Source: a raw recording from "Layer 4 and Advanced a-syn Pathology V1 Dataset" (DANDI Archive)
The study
Alpha-synuclein preformed fibrils, which seed Lewy-like aggregates, were injected into mouse primary visual cortex (V1). Neuronal calcium was then imaged in vivo: layer 4 at 3-6 months after injection, and another mouse line at an advanced stage.

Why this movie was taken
It is one of many runs collected to follow cortical activity after injection, not chosen for its content. It is a spontaneous activity run in live Scnn1a-Cre:GCaMP8s mouse 1087, 5 months after injection; the file does not say whether the mouse got fibrils or was a control. Two-photon imaging of GCaMP8s, mainly in layer 4 excitatory neurons; it brightens when they fire and does not label aggregates. Left: fluorescence, fixed contrast. Right: same field, dF/F above each pixel's 30th percentile in this clip, black 0% to white +113%; fine speckle is noise, embossed edges are tissue motion. Raw rate 10 Hz; four raw frames averaged per movie frame (0.4 s), so faster events are blurred. The clip is 59.6 s (150 frames) from raw frames 1766-2365 of 3000. Frames were rigidly aligned (largest shift 3 px), smoothed and downsized; bleaching was not corrected. Scale not recorded; orientation may be rotated or mirrored.

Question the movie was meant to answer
Which cells in this field change their calcium signal during a spontaneous run, when, and how are those changes distributed in space and time?

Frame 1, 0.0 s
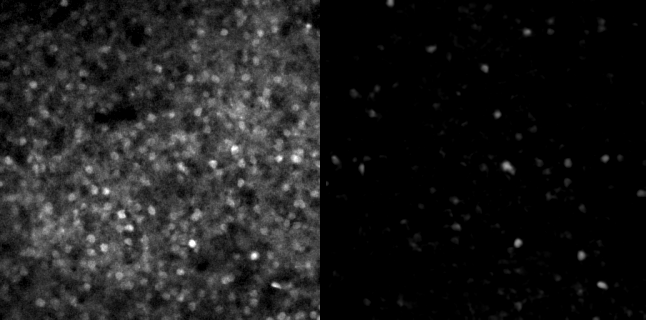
The layer 4 excitatory neurons of this mouse's visual cortex are in a sparse firing state as the clip opens. Several hundred small, closely packed cell bodies carry GCaMP8s, but only a couple of dozen stand clearly above their own baseline. These active cells are scattered among silent neighbours, with one touching pair or cluster near the middle of the field. Cells that are bright in raw fluorescence need not be firing, since expression level and resting calcium also set that brightness. The haze between somata is probably neuropil, and the elongated dark gap is probably a blood vessel, which carries no indicator.

In V1 generally, these neurons receive thalamic input, excite one another locally and pass activity on to layer 2/3. Each spike opens voltage-gated calcium channels; calcium binds the sensor, which brightens quickly and fades over some hundreds of milliseconds, so a 0.4 s frame merges spikes within a burst.

With no stimulus sequence described for this spontaneous run, the clip asks which cells become active, and whether singly or together. In other work, alpha-synuclein aggregates can alter neuronal excitability, but this mouse's treatment is unknown and the sensor does not show aggregates. One frame cannot tell whether these signals are rising or decaying.

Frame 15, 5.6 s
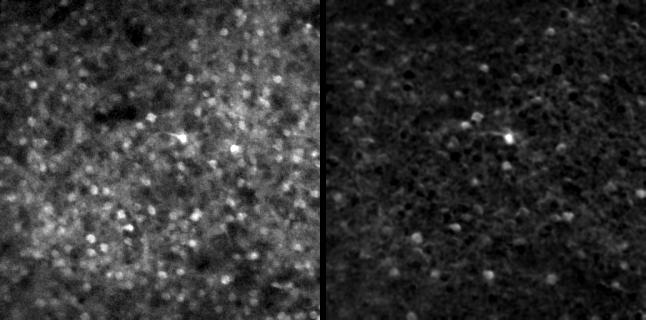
The layer 4 neurons fire in turn rather than as one synchronous group. The central cluster was still rising at the opening: it is brightest from 0.4 to 1.2 s and then fades, while two cells nearer the vessel reach the top of the scale by 0.8 s and hold it until about 2.0 s, one of them fading only after 3.6 s. Two cells farther below join at 1.6 s, and one beside the vessel at 2.8–3.2 s. By 4.8 s most signals have subsided. One neuron near the centre, weakly active at 3.6 s, then brightens strongly at 5.6 s along with a thin process, probably a dendrite carrying spike-driven calcium.

Onsets fall within a frame or two, while one of the lower cells takes about three seconds to fade, longer than a brief response would last, so it probably kept firing.

The fine mesh between somata also rises and falls across the field: high from 0.4 to 1.6 s, again from 2.8 to 3.6 s and at 5.6 s, low at 2.0–2.4 and 4.8–5.2 s. At its peaks it gains about 15%, while many labelled somata stay near their quiet level and so look like dark holes. A change in overall brightness would not spare them, so the mesh probably reports shared activity in dendrites and local axons. In layer 2/3 of V1, neuropil fluctuations are likewise coherent over at least 200 µm (PMC5519560). The image at 5.6 s is slightly soft, so focus may add a little there.

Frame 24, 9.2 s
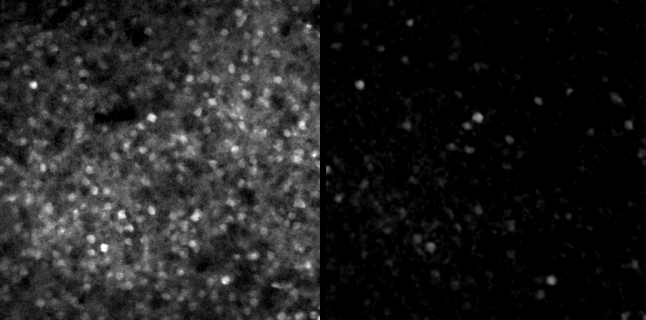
Firing passes to other scattered layer 4 neurons while the central one quiets. Its soma peaks at 6.0 s and fades gradually to a weak signal at 9.2 s, and its process is hard to see by 7.2 s. A thin process has more membrane for its volume, so it probably clears calcium faster than the soma, though its weaker signal would also vanish sooner.

A distant neuron on the far side of the field peaks at 6.4 s, has lost about half its signal by 8.0 s and is back to baseline by 9.2 s, while another below it stays bright until 7.2 s. A neuron on the opposite side is strongly active by 8.0 s, and one far below it by 8.4 s. Of the two neighbours at the vessel's end, one holds a steady plateau until about 8.4 s, whereas the other peaks at 6.0 s, dips and peaks again at 8.4 s, probably in two bursts. Neighbours thus do not share one time course, and no wave crosses the field.

The neuropil mesh rises again from 7.2 s, peaks at 8.0–8.4 s and is gone by 9.2 s. Its dark soma-sized holes are mostly labelled cell bodies that stay quiet, as expected when dendrites and axons are active around silent neurons.

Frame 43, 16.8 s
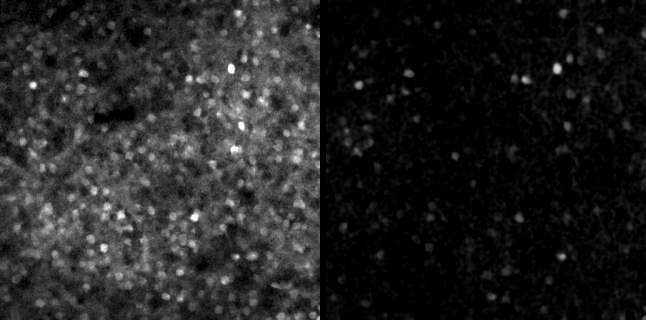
Activity shifts to layer 4 neurons on the far side of the field from the vessel, where several brighten together at 9.6–10.0 s with some local haze. One of these distant cells fades over the next few seconds; another stays strong until about 13.6 s, then declines to a weak signal. A third, also active from 10.0 s, strengthens after 12 s and is still bright at 16.8 s. GCaMP8s decays too quickly for a single burst to explain this, so this neuron probably kept spiking. The vessel-end neuron that had been active has nearly quieted by 10.4 s.

Nearer the vessel, one neuron builds from about 11.6 s, stays near the top of the scale from 12.4 to 15.2 s, then fades, while its adjacent partner becomes brighter only from 16.4 s. This handover argues against a shared local drive of equal strength. On the opposite side, one neuron fires at 9.6 s and again at 12.4–13.6 and 15.6 s, losing more than half its signal between the later peaks. Those dips and recoveries fit repeated bursts, each decaying before the next.

Diffuse neuropil signal also rises from 12.0 s, peaks at 12.4 s and falls by 14.4 s, then returns at 14.8 s. It probably reflects shared activity in dendrites and axons.

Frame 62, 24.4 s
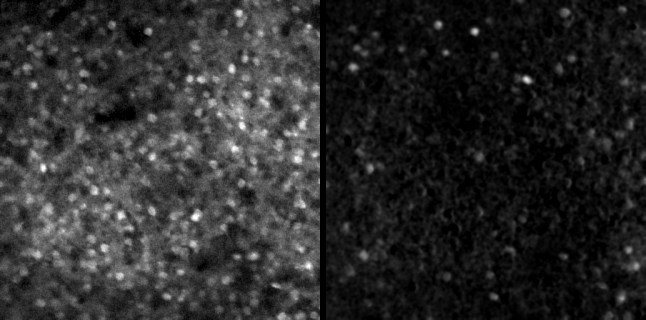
The layer 4 neurons pass through a lull, then several become active together with different durations. From 18.0 to 19.2 s signals weaken almost everywhere; the long-active far-side neuron dims but does not go silent. It is at full strength again by 20.0–20.8 s and faded by 24.4 s, so its activity probably comes in repeated bouts. Of the adjacent pair, the cell that had just taken over brightens from 19.6 s and holds the top of the scale from 22.4 to 23.6 s, while its former partner gives only a weak signal. A third cell, touching that partner, brightens sharply with them and peaks at 20.4 s, then wanes. This small cluster probably shares input, with each cell differing in how strongly and how long it fires. A thin process, probably a dendrite, trails from the sustained cell around 22.4 s.

A small group on the opposite side also fires around 20.0 s. Another neuron, beside a smaller dark gap, strengthens from 20.8 s, peaks at 23.6 s and is declining by 24.4 s, when a few distant cells appear.

The neuropil signal rises from 19.6 s, peaks at 20.8 s and then comes and goes: up at 22.0 s, almost absent at 22.8 s, back at 23.2 s. A shared rise in excitation, perhaps from arousal or thalamic input, could explain both neuropil and somatic recruitment.

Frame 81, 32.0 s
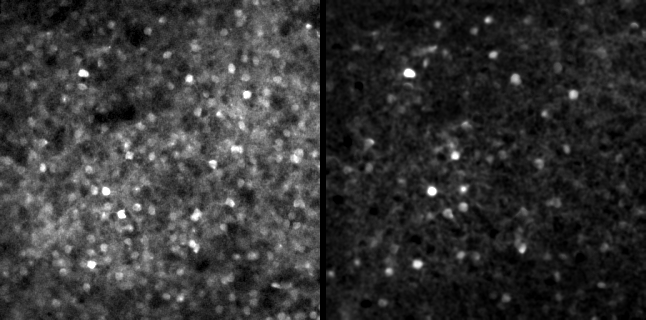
The layer 4 network recruits new neurons in a series of increasingly strong shared pulses separated by quiet gaps. A tight group in the lower far-side corner, lit from 24.8 s, keeps firing in bouts through about 29 s, and a neuron far above the central cells is strong from 26.0 to 30.8 s before it fades. Both persist while the neuropil signal falls to near nothing at 28.0 and 29.6 s, so low shared activity does not silence every cell.

The neuropil rises at 28.8 s, and again at 30.4 s to its highest level so far, more than 20% above baseline. Several cells above the vessel reach the top of the scale in that second pulse. A neuron below the vessel, with no clear signal at 30.0 s, starts with it and is near the top of the scale by 30.8 s, probably through a strong burst. Another, above the vessel, brightens at 30.4 s, weakens and then climbs to full strength in a further pulse at 32.0 s, when several more cells join. Active cells remain scattered among silent neighbours.

New compact somatic signals arriving with each neuropil rise strengthen the case for a shared excitatory drive, with cells differing in threshold or input. The dark, soma-sized holes in the raised neuropil are mostly labelled cell bodies near their quiet level, as expected for neurons not recruited.

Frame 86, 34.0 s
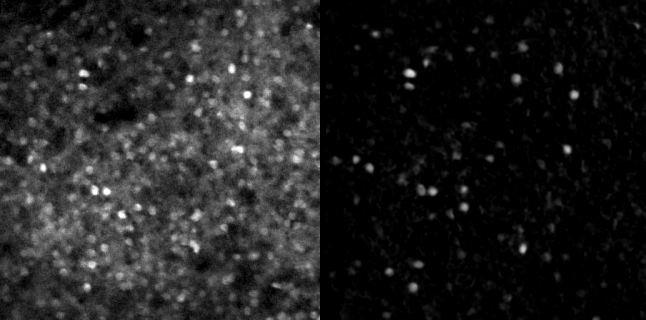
The layer 4 network recruits another set of neurons about a second after the pulse at 32.0 s, then begins to quiet. The neuropil signal drops within one frame after 32.0 s, rises again to 33.2 s and is almost gone by 34.0 s. At 33.2 s new cells brighten in step with it: two neighbours far to one side of the central cells, the partner touching the strongly active neuron below the vessel, one near the bottom, and the partner of the vivid neuron above the vessel. These somata stay visible after the neuropil has faded, which favours real firing from a further pulse of shared excitation over movement.

The earlier set decays on its own schedule. The neuron below the vessel stays near the top of the scale through 33.2 s, then loses almost half its signal by 34.0 s, as expected when a strong burst ends and calcium clears, whereas the one above the vessel stays bright and probably keeps spiking. The image is slightly displaced and softer at 34.0 s, so movement may exaggerate the final decline in small cells.

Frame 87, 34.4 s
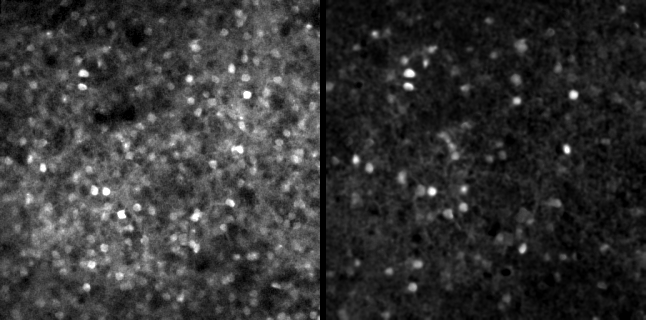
The layer 4 neurons resume strong calcium activity within one frame, probably from another pulse of shared excitation. Neuropil signal returns across the field, and both neighbours above the vessel brighten. The neuron below the vessel, which had been fading, rebounds almost to the top of the scale, while its touching partner barely changes, so the same pulse re-excites one cell and not its neighbour. Another cell far to one side strengthens too, and on the far side a neuron that was at baseline jumps to a strong signal beside two cells that do not join in. Most somata stay near baseline. Below the centre, a soma gains signal along with a thin process. A curved, beaded strand running into a central soma also appears, probably a dendrite invaded by spike-driven calcium, though a row of small cells is possible.

The image is sharper than at 34.0 s, so the fall just before was probably exaggerated by movement. The selective changes are nevertheless firing, because neighbouring cells take different courses within the same frame. The neuropil peaks since 28.8 s are spaced 1.2–1.6 s apart, too few to establish a rhythm. The few dark soma-sized spots mostly mark labelled cells that were not recruited.

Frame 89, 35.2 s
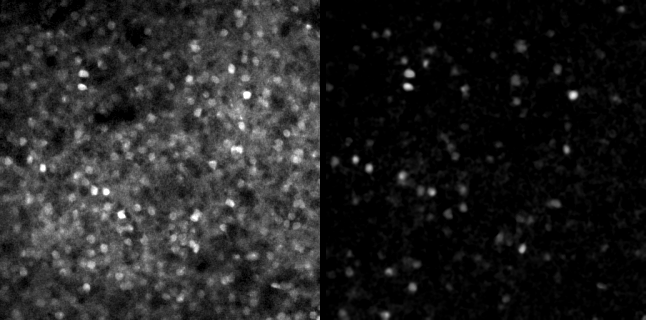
The layer 4 network winds down from the latest pulse: shared neuropil activity falls away first, while cell bodies fade at their own rates. The neuropil signal drops by 34.8 s and is almost gone by 35.2 s, but many somata remain visible and in place. The tissue is steady and in focus, so this fits brief shared excitation followed by slower calcium clearance in somata. About 8% of the labelled cells are active at 34.8 s, an unusually large share for this field.

The partners above the vessel and a neuron on the far side remain strongest, probably through continued spiking. The vivid neuron below the vessel and its neighbours fade steadily. A cell between that neuron and the pair far to one side, and another above the central cells, instead strengthen at 34.8 s before weakening, so not every cell peaks with the neuropil.

The thin process below the centre is lost by 34.8 s, whereas the beaded strand fades more gradually with its soma. Their similar decline fits a dendrite of one cell, but does not prove it.

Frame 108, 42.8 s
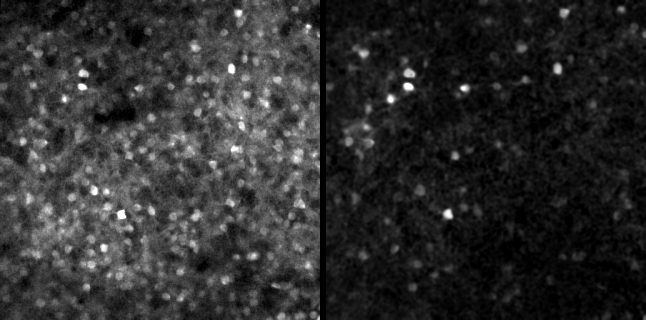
The layer 4 network winds down, then a new set of neurons fires, this time concentrated near the vessel. Weak neuropil rises at 36.4 and 38.0 s interrupt the decline, but by 39.2 s few cells remain above baseline. On the far side, the long-active neuron fades as one near it strengthens to a peak at 40.0 s.

A neuron below the centre brightens at 39.6 s, reaches the top of the scale at 40.8 s and stays bright at 42.8 s, probably through renewed spiking. A broad neuropil pulse peaks at 40.4 s. The pair above the vessel separates: the lower cell has its own bout at 40.8 s while the upper sinks to baseline. Both then rise together from 42.4 s, and a neighbour joins strongly. The final joint rise favours shared input, with the lower cell easier to recruit.

A neuron above the vessel's other end also lights up, together with a short row of separate cell bodies beside it; the far one carries a short process, probably a dendrite. A nearby cell group on the vessel's side of the field brightens with the haze between them. At 42.8 s the neuropil is strongest there, about 20% above baseline against 5–10% over the far half of the field, with the tissue steady. This suggests local rather than field-wide drive.

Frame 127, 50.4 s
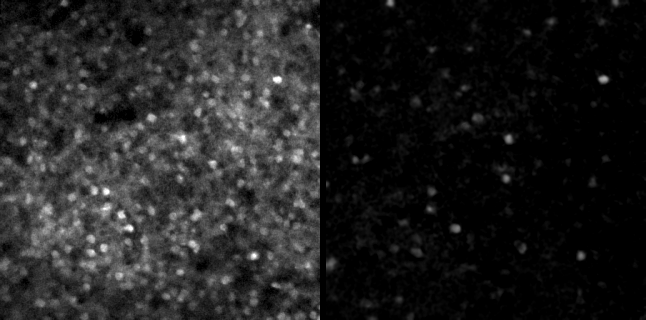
The layer 4 network passes activity from the vessel-side cells to a scattered set, falls nearly silent, then starts recruiting again. The neuropil signal peaks at 43.6 s, and by 44.0 s new neurons fire on the far side and beside the neuron below the centre, while that neuron begins to fade. The upper cell above the vessel dims before its partner, again suggesting a shared start but unequal firing durations. The neuron at the vessel's other end stays bright through 44.0 s after the row of cells beside it has faded, so joint recruitment did not give them a common duration.

By 46.4 s most signals have decayed. The new cell below the vessel remains active through 48.4 s, probably through repeated spiking, and a lower far-side neuron fires from 46.8 s without any strong neuropil rise. Almost everything is quiet at 49.2 s; the image is also unusually soft, so movement may deepen this lull.

A new neuropil pulse follows at 49.6–50.0 s. A central neuron starts with it and a far-side neuron that fired at 44.0 s joins at 50.0 s. The pulse has already gone at 50.4 s, when these somata are still active with little neuropil signal around them, as expected if somatic calcium outlasts a brief shared drive.

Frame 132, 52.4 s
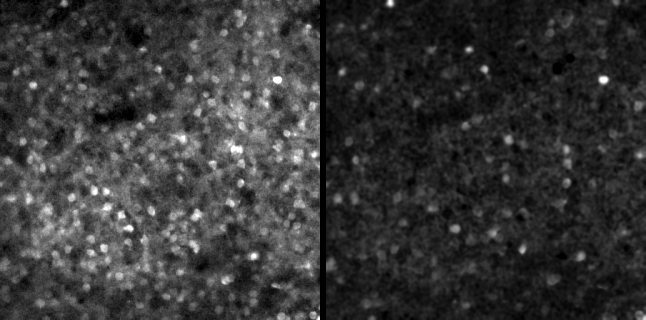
The layer 4 network fires in two brief rounds, recruiting different neurons each time. At 50.8 s the neuropil signal rises as one central neuron and another toward the lower far side brighten sharply within a frame. The central cell has lost most of its signal by 51.6 s, as after a short burst, while the lower one declines more slowly. The far-side neuron already active at 50.4 s reaches the top of the scale and stays there through 52.4 s, and a cell at the field's upper edge also stays strong; both probably keep spiking even at 51.6 s, when neuropil is nearly silent.

Neuropil returns at 52.0 s and peaks at 52.4 s, followed by a short row of far-side neighbours, two of them faintly active earlier. Two cells above the centre build over both frames. The image is sharp and the tissue steady at 52.4 s, so a second pulse of shared excitation is the better explanation. The darkest soma-sized spots in it are labelled neurons that are silent now, including a far-side cell that fired for long stretches earlier and has dropped below its own usual level.

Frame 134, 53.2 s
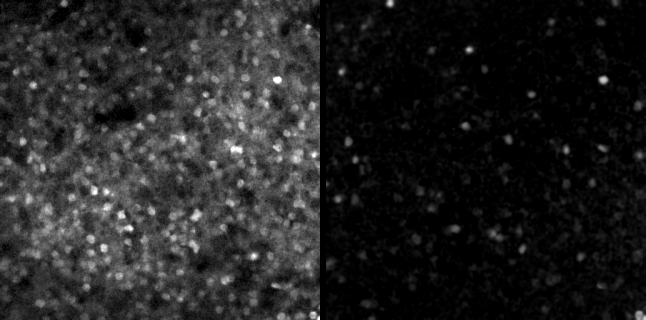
The layer 4 network comes out of its second pulse: shared neuropil activity falls in steps at 52.8 and 53.2 s, while scattered neurons keep or gain calcium. The image stays sharp, so the fall is probably the end of the shared activity rather than a change of focus.

The neurons in the far-side row part company. The upper one strengthens at 52.8 s before fading, the middle one loses most of its signal in one frame, and the lower one fades by 53.2 s, so joint recruitment did not give them a common firing duration. Of the two cells above the centre, one stays bright while the other fades. The strongest far-side neuron and the upper-edge cell remain high, probably through continued spiking.

A few neurons rise against the decline: one between the centre and the strongest far-side cell builds through 53.2 s, and an elongated one below that cell strengthens at 52.8 s and persists. Their opposite course favours cell-specific firing.

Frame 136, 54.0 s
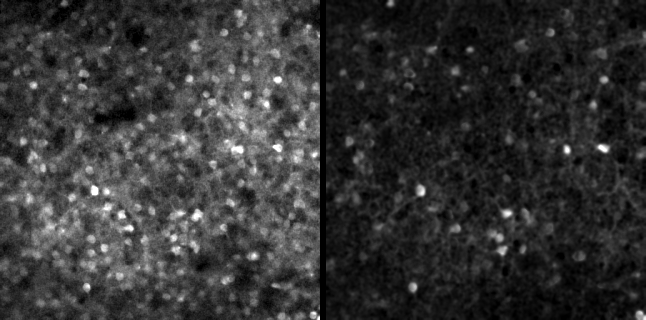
The layer 4 network falls nearly silent, then fires a third round within one frame. Most somata and the neuropil keep losing calcium through 53.6 s. By 54.0 s neuropil signal has returned across the field and a scattered set of neurons brightens: one below the vessel, one near the bottom, a loose group below the centre, and two far-side neighbours. One of those neighbours is the elongated cell that persisted through the lull; it and its partner are now near the top of the scale, probably because fresh spikes add to calcium already raised.

A thin process appears at the brightest soma of the group below the centre, and a fainter line runs from the neuron below the vessel; both are probably dendrites carrying spike-driven calcium.

The strongest far-side neuron and the upper-edge cell gain nothing beyond the rising background, so their sustained firing is probably ending. The image is softer at 53.6 s than at 54.0 s, which may sharpen the apparent contrast between the two frames. The neuropil gain of about 17% is not explained by this, because many labelled somata within it stay near their quiet level.

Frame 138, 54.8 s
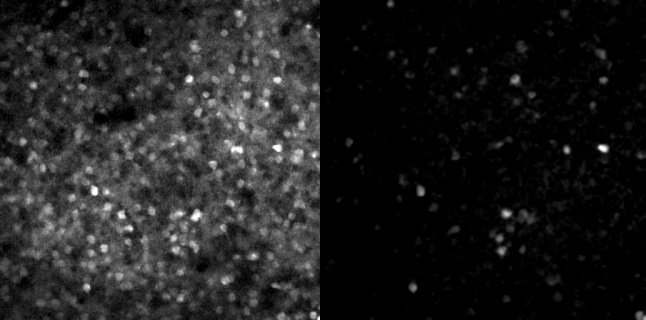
The layer 4 network ends its third round quickly: shared neuropil activity collapses within one frame, while the recruited cell bodies lose calcium more slowly. At 54.4 s the haze is nearly gone, yet the neurons below the vessel, near the bottom and below the centre remain bright, then dim further by 54.8 s. The image stays sharp and steady through both frames, so this fits a brief pulse of spiking followed by somatic calcium clearance.

The two far-side neighbours separate: the outer one stays near the top of the scale, probably through continued spiking, while its partner fades over both frames. A neuron above the centre instead strengthens steadily from a weak signal, so some firing continues to build after the shared pulse.

Both thin processes are lost by 54.4 s, before their somata fade, as expected if small dendrites clear calcium faster, though their weaker signal would also disappear sooner.

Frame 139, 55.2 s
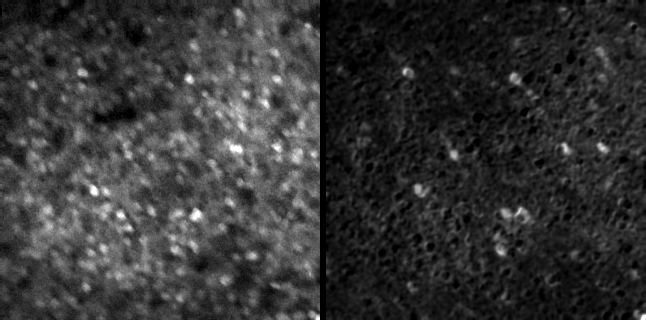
The tissue itself probably moves during this interval, perhaps because the mouse shifts posture or starts to run, so most of the apparent network change cannot be read as firing. The raw somata blur together, and dark soma-sized holes with bright crescents appear throughout the field. Blur spreads light from somata into the surrounding neuropil, so it lowers labelled cell bodies and raises the mesh between them. Silent cells within active neuropil also look like holes in sharp frames, but here far more somata darken than in any earlier pulse, so blur is the main cause. A real neuropil rise could still be hidden underneath.

The crescent beside a brightly labelled neuron below the centre, and the stretched signal of the inner far-side neighbour, also fit displacement. The outer neighbour dims, perhaps as its firing ends, but blur would lower its peak too.

Two compact gains are better candidates for firing: a neuron above the vessel, also clear in the raw image, and one just below the vessel's end with a faint process. Both need a steadier frame to confirm them.

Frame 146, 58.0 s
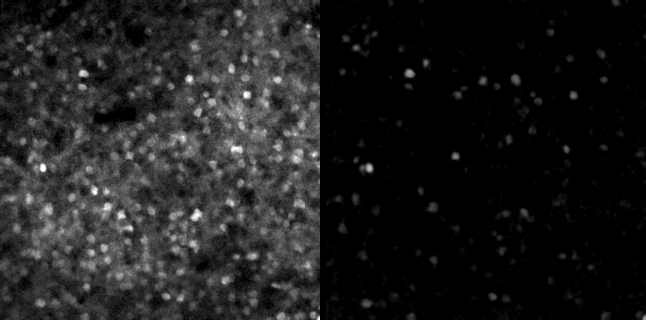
The layer 4 network completes a brief shared pulse as the tissue steadies, then falls to sparse firing. At 55.6 s the image sharpens and many cells prove newly active, more than in any other single frame so far, although residual movement may add a few. Both candidates are real: the neuron above the vessel and the one just below its end are near the top of the scale. The inner far-side neighbour is compact and very bright, so it probably fired again across the blurred frame.

The raised neuropil falls at 56.0 s and is weak by 56.8 s. The inner far-side cell and the one below the vessel's end fade over about two seconds, consistent with calcium clearance after a burst, while the neuron above the vessel stays at the top of the scale until 57.2 s, probably through continued spiking.

A neuron on the vessel's side of the field rises only from 56.4 s and peaks at 57.2 s, so recruitment continues after the shared activity fades. By 58.0 s many faint somata remain above near-silent neuropil, with the tissue steady again, which fits residual somatic calcium after the pulse.

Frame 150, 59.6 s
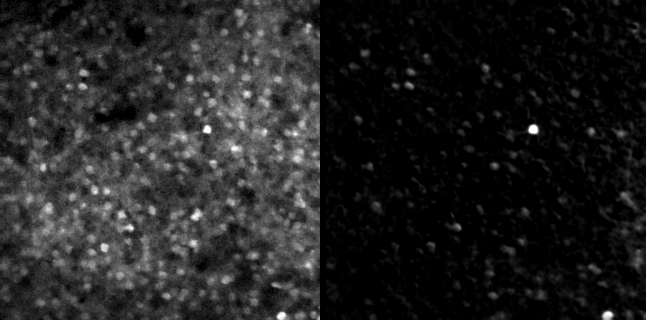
The layer 4 network ends the clip in sparse firing, dominated by two distant neurons rather than a strong shared pulse. A brief, modest neuropil rise passes at 58.4 s with few new cells. A neuron between the centre and the far side is weakly active then, holds its signal at 58.8 s as the neuropil falls, then jumps to the top of the scale at 59.2 s and stays there, probably as a few spikes give way to a strong burst. Another, at the lower far-side corner, follows a similar course. Both are compact and bright in the raw image, so movement cannot explain them.

Above the vessel, the upper cell weakens while its partner and a neighbour stand out from 58.4 s, then also fade. The vessel-side neuron loses calcium steadily, as expected when firing stops.

Haze along the far edge at 59.2 s may include local neuropil activity, but embossed edges and a small tissue shift implicate movement. Across the clip, scattered neurons take turns firing, often within shared pulses, with no visible travelling wave and no steady rhythm; this mouse's unknown treatment leaves any link to alpha-synuclein open.

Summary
Layer 4 excitatory neurons in V1 generally combine thalamic and local input, and GCaMP8s reports their spiking as calcium rises. Here most neurons stayed near baseline while small, scattered sets took turns firing: about 30% of some 410 labelled somata gave a clear rise during the minute, but no more than about 8% at once. Activity was sparse at 0.0 s, and cells then peaked in turn until about 17 s, including a far-side group that started together at 9.6–10.0 s. After a lull at 18.0–19.2 s, several neurons became active at 20.0–24.4 s. A run of neuropil pulses at 28.8, 30.4, 32.0, 33.2 and 34.4 s, strongest at 30.4 s, recruited larger sets. A vessel-side group followed at 42.4–42.8 s. After near silence at 49.2 s, different neurons joined pulses at 49.6, 50.8, 52.4 and 54.0 s. Tissue movement obscured 55.2 s, but compact firing was clear at 55.6 s, and two distant neurons dominated by 59.6 s. Somata often outlasted the neuropil signal, some through probable repeated spiking and others through slower calcium clearance. The neuropil pulses probably reflect shared excitation: they did not follow tissue displacement, and many labelled somata stayed quiet within them.

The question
The movie answers this partly. Compact somatic signals clearly identify changing neurons: the scattered cells at 0.0 s, the far-side group at 10.0 s, the pair above the vessel at 42.8 s, the far-side neighbours at 54.0 s and the two final neurons at 59.6 s. Active cells were spread among silent ones, with occasional local pairs or groups. Most strong signals lasted one to several seconds, typically about 3 s, and no travelling wave was visible. Shared recruitment is likely around 28.8–34.4, 42.8 and 49.6–55.6 s; about eight cells started per frame while neuropil rose steeply, against about one while it fell. Pulses came 1.2–1.6 s apart in the middle run, but no rhythm held across the clip. Spike counts, sub-0.4 s order and weak responses cannot be resolved. Fibril seeding raised spontaneous activity and synchrony in layer 2/3 of somatosensory cortex nine months after injection in another study (PMC8643497), but a fibril effect cannot be judged here.

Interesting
Neighbouring neurons started together but stopped separately. The pair above the vessel rose together from 42.4 s, then its upper cell faded first; the far-side neighbours at 54.0 s also diverged. They may share input but differ in excitability or inhibition. I am moderately confident; motion-corrected 10 Hz traces with neuropil subtraction, then paired recordings, would test this.

Neuropil signal and somatic firing were linked at onset but separated afterwards. Neuropil fell quickly at 54.4 s, with the tissue steady, while recruited somata remained bright, and some cells fired during neuropil lulls. Incoming or local axons and dendrites may be briefly co-active while somata integrate differently. Fast calcium in thin processes makes neuropil signal strong with jGCaMP8 sensors (PMC10060165). Confidence is moderate; a static structural label and separate axonal calcium imaging would help.

Thin processes lit with somata at 5.6 and 54.0 s and faded from view before them. They are probably dendrites clearing calcium faster, although weaker signal is an alternative. Confidence is low to moderate; sparse labelling and faster, higher-magnification imaging could compare decay rates.

